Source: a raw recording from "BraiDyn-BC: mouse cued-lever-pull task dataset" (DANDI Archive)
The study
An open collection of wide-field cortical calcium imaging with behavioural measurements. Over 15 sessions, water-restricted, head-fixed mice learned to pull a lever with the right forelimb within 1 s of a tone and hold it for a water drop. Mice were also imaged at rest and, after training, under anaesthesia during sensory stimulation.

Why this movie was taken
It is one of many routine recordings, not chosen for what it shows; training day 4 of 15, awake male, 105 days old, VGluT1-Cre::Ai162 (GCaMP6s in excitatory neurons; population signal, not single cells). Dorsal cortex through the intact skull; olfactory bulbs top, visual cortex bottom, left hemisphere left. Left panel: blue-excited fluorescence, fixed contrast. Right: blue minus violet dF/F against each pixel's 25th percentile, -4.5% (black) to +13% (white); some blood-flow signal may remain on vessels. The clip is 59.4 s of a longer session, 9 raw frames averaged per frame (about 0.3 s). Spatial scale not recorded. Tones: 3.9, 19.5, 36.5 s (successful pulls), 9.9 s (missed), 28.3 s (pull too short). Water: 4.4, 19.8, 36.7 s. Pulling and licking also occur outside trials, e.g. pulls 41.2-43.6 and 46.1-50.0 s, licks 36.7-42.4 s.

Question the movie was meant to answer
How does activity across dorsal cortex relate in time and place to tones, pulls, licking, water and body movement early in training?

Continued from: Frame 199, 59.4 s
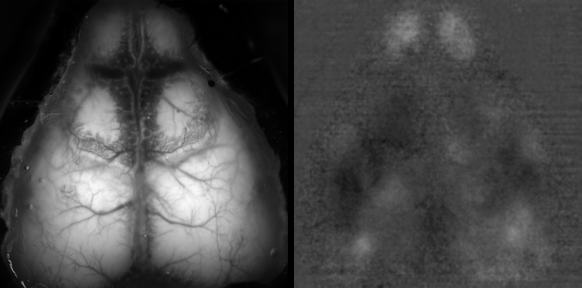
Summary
Spiking excitatory neurons admit calcium, which GCaMP6s reports as pooled fluorescence with roughly a second's lag. Thalamic, callosal and neuromodulatory inputs normally coordinate regions and hemispheres, while blood flow follows activity. Here, dorsal cortex moved between two mostly bilateral states set by the mouse's own bouts of licking and pulling. Limb and lateral frontal circuits were active during every lick bout, rewarded (4.2-8.5, 19.7-24.4, 36.7-42.4 s) or not (10.1-11.4, 15.5-18.6, 27.5-29.2, 31.8-33.1, 43.9-48.0, 52.5-54.4, 57.6-58.5 s), and fell within one to two seconds of its end. Medial frontal and retrosplenial cortex burst as licking ended near 8.5 s, and medial frontal cortex after 48.0 s. Visual cortex gave its strongest response at 28.8 s.

In the still intervals, limb territories sank while probable barrel cortex rose and the olfactory bulbs dipped (15.3, 27.0, 35.7, 52.2, 57.3 s). Each new lick onset then brought a venous surge within 0.6 s (4.2, 10.2, 15.6, 19.8, 27.6, 32.1, 36.6, 44.1, 52.5, 57.6 s). The bulbs peaked 0.5-1.5 s after most bouts ended, plausibly as sniffing resumed.

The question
The movie answers this partly. Limb and lateral frontal activity follows licking closely (correlation 0.7-0.8 at a 0.3 s lag) and the load sensor (0.8-0.9), but the lever only weakly (0.2-0.4). Lateral frontal activity faded when licking stopped although pulling continued (42.4-43.6 s). The missed tone was followed by a broad response, but licking began 0.2 s after it, so it does not isolate a tone response; nor does any other trial. Similar activity without tone or water shows that neither is required. A left-hemisphere bias suiting the right paw appeared around the pulls at 24 and 54 s, but not consistently. Licking, posture, pulling and arousal overlap within the indicator's lag, and venous signal covers the first half second of each bout. Five tones cannot show learning.

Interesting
1. Veins brightened at all ten lick onsets after the clip began, and lick onsets in other recordings of this dataset usually did the same. Blue and violet fluorescence both rose, and sideways shift was negligible, so less blood in the veins during bracing is likely. I am confident of the timing, less so of the cause. Recording abdominal muscle and intracranial pressure would test it.

2. Limb territories sink into compact, often right-deeper dips while the mouse is still. The violet signal estimated from the two panels is 1-2% high in most of these dips, so delayed vasodilation is unlikely. Reduced firing is more plausible, with the subtraction deepening the dip; violet may also depend slightly on calcium. The original violet recordings and electrodes would separate these.

3. Visual cortex begins rising before the short-pull tone, after licking has started, then surges and outlasts limb activity (27.9-30.0 s). Local vasodilation follows within a second. Eye opening, visual input or arousal-related gain could explain it. The response is clear, but it occurred this strongly only once. Pupil and eyelid tracking, with repeated tones in darkness, would test these alternatives.

